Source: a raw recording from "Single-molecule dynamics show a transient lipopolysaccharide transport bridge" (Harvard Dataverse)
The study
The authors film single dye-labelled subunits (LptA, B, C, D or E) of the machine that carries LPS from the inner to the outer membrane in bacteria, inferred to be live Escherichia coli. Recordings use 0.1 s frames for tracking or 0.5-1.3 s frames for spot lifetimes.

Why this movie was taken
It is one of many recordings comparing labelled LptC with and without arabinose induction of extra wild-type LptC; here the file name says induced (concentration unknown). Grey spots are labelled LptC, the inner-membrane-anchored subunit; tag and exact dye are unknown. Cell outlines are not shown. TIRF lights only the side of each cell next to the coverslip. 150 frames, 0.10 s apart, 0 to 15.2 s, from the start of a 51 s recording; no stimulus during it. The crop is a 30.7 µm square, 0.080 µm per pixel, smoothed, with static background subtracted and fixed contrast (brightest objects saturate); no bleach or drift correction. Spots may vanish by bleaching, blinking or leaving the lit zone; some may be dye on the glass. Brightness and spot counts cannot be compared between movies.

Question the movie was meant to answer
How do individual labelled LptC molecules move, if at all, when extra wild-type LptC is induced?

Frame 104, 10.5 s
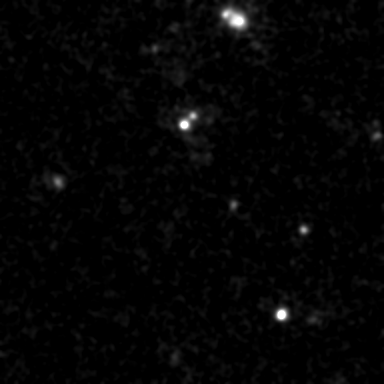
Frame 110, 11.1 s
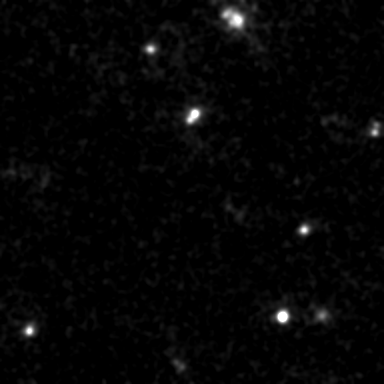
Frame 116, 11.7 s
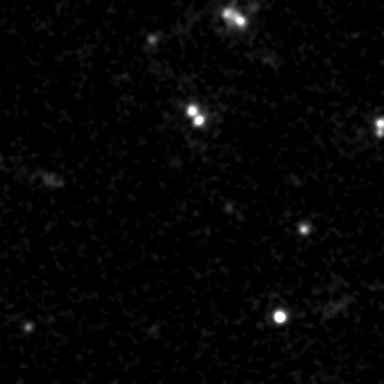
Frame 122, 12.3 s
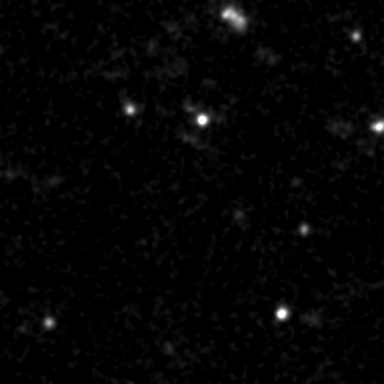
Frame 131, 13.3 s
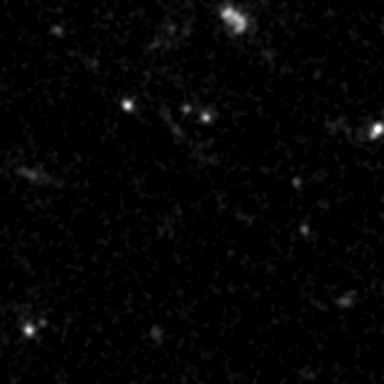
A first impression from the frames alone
One slow LptC travels much farther than the population's step size predicts, then stops. Seen: if identities held through the 11.3 s merger, this copy goes about 2 µm in nearly one direction between about 10 and 13.4 s, then stays within about 0.3 µm to 15.2 s. Its partner drifts about 1 µm the opposite way. Inference: the summary's median step of 0.08-0.10 µm per 0.1 s, read as simple diffusion, gives about 0.03 µm²/s. The chance of a 2 µm displacement in 3.5 s is then of order 1 in 10,000 or less. If identities swapped at the merger, one copy still goes about 1.4 µm in 2.2 s. A slow copy that travels and then halts could be an LptC-LptB2FG assembly without a completed bridge that then finds an anchor. It could also be a copy alternating between states or riding a shifting cell. Distances are read from the contact sheets, and the track was chosen because it stood out.

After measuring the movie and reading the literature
LptC's long excursion is compatible with random wandering
One labelled LptC molecule, 1 of 178 moving tracks in six movies, really did travel about 2.3 micrometres in 3.7 seconds, but random wandering would give one track this extreme in roughly 15-50% of such six-movie sets, and it did not become immobile afterwards.

What could not be tested comes first. No cell outline or partner protein was imaged in this movie, and the source paper could not be opened. The cause of the movement is therefore inferred. Judged within its own movie alone, the track is also unusual (P about 0.02).

LptC is anchored in the inner membrane, so a labelled copy should wander unless something holds it. The first reader saw one copy cross about 2 µm and halt, at estimated odds of 1 in 10,000.

The travel is real. Two-Gaussian fits give 2.31 µm net between frames 99 and 135, while the partner drifts 0.9 µm the opposite way. Fixed spots move under 0.08 µm. The two spots stay at least 0.42 µm apart, and keeping identities is strongly preferred in all 12 frames around the encounter.

The halt is not supported. After frame 135 the copy still steps 0.084 µm per frame (median), against 0.03-0.04 µm for fixed spots, and its diffusion coefficient overlaps earlier segments. It may have slowed, but it is not immobile.

The extreme odds came from a low diffusion coefficient, about 0.03 µm²/s. Allowing for the 100 ms exposure, this copy has 0.064 (0.043-0.088), although that fit includes the excursion itself. At the value left after removing drift, 0.040, it never travelled so far in 6,000 simulations. The population has a median of 0.06, so 0.064 is not a special value.

Many tracks were available: 178 mobile ones in six movies, of which this ranks second. Random walkers with their own parameters produce at least one such excursion in 43-51% of simulated sets without cell walls, and in 15-37% inside a strip as narrow as a cell. Leaving out the uninduced movie, the strips give 9-22%. The best drift score is also ordinary (P = 0.38), with a test that recovers an imposed 0.6 µm/s in 95% of cases, but 0.3 µm/s in only 26%. The only longer track, in an uninduced control, is dim and possibly mislinked.

Evidence the other way remains: persistent step correlations, a direction-shuffling p of 6.5e-5 that ignores blur, and a common 0.6 µm upward shift of both spots that suggests slight cell motion.

Diffusion at 0.04-0.06 µm²/s is ordinary for E. coli inner-membrane proteins (PBP2; MtlA). Directed envelope motion is more than ten times slower than this run. The most likely reading is a true but chance excursion, chosen because it stood out. It gives no evidence of a complex finding an anchor, and a directed run in this single track is not excluded.

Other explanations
1. Genuine directed motion or state switching in A (about 12%). For: the 'against' list above; drift model gains 7.5-7.7 log units, v about 0.66 µm/s. Against: not exceptional over six movies; speed is over ten times the 10-40 nm/s of Rod complexes (PMC7089770).
2. Cell rolling, sliding or bending carries or helps the spot (about 10%). For: A and B both shift about 0.6 µm upward in frames 101-128; their y displacements correlate at lag 8 (r=0.44, overlapping windows, n=23). Against: lag-1 correlations near zero or negative (x -0.24, y 0.03), x travel opposite, hazy neighbouring outlines keep roughly their place. The decisive test, a live cell outline, cannot be run on this movie.
3. LptC-LptB2FG without a bridge that then finds an anchor (about 2%). Against: no immobile end state. Decisive test, co-imaging LptB or LptF, not available.
4. Identity swap or stage drift (<1%): rejected.

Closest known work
Nearest opened: PMC7089770, single-molecule TIRF of E. coli PBP2, an envelope protein. Same: most molecules diffuse (mean D 0.042 µm²/s), 22% immobile; D similar to here. Differs: another protein; its persistent motion is tens of nm/s.
PMC5627921 (opened): FRAP of inner-membrane MtlA, D about 0.06 µm²/s, data do not support cell-wall synthesis driving membrane mobility. Same D; different protein and method.
PMC5147803 (opened): TonB confined to 0.27 µm radius, exposure blur modelled. Differs: confined, not ranging.
PMC13056362 (opened): testing single tracks for directed motion, blur bias, multiple-testing correction. Method only.
PMC10842706 (source; could not be opened).
PMC11898776, PMC12738788, PMC12498426, all opened: Lpt papers; passages read contain no LptC tracks.
Left as new: nothing established; only that one LptC track ranged 2.3 µm.

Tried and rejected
First automatic linker had a frame-offset bug that linked only every second frame; all its numbers were discarded and redone. Checks stopped partway on code errors in the population part; only output printed before the error is used. The direction-shuffling null (window-corrected p 6.5e-5) ignores exposure blur, which alone correlates successive steps by up to +0.25 and understates long-lag spread by about 1.5x; replaced by blur-aware models and then by strip models of a narrow cell, because unbounded 2D diffusion overpredicts long tracks (12.5 expected above 1.5 µm, 5 observed; the strips expect 5.0-7.7). Stage drift, repeated frames and identity swap rejected. A and B as one rigid rotating body rejected: separation varies 0.42-2.4 µm.
Could processing make it? Smoothing, 2x enlargement and background subtraction cannot move a spot 30 pixels; saturation and blur affect single steps. The crop and the 150-frame excerpt were chosen as spot-rich, and the track as striking, so selection is the main concern. TIRF shows a flat projection of a curved cell and hides the far side.

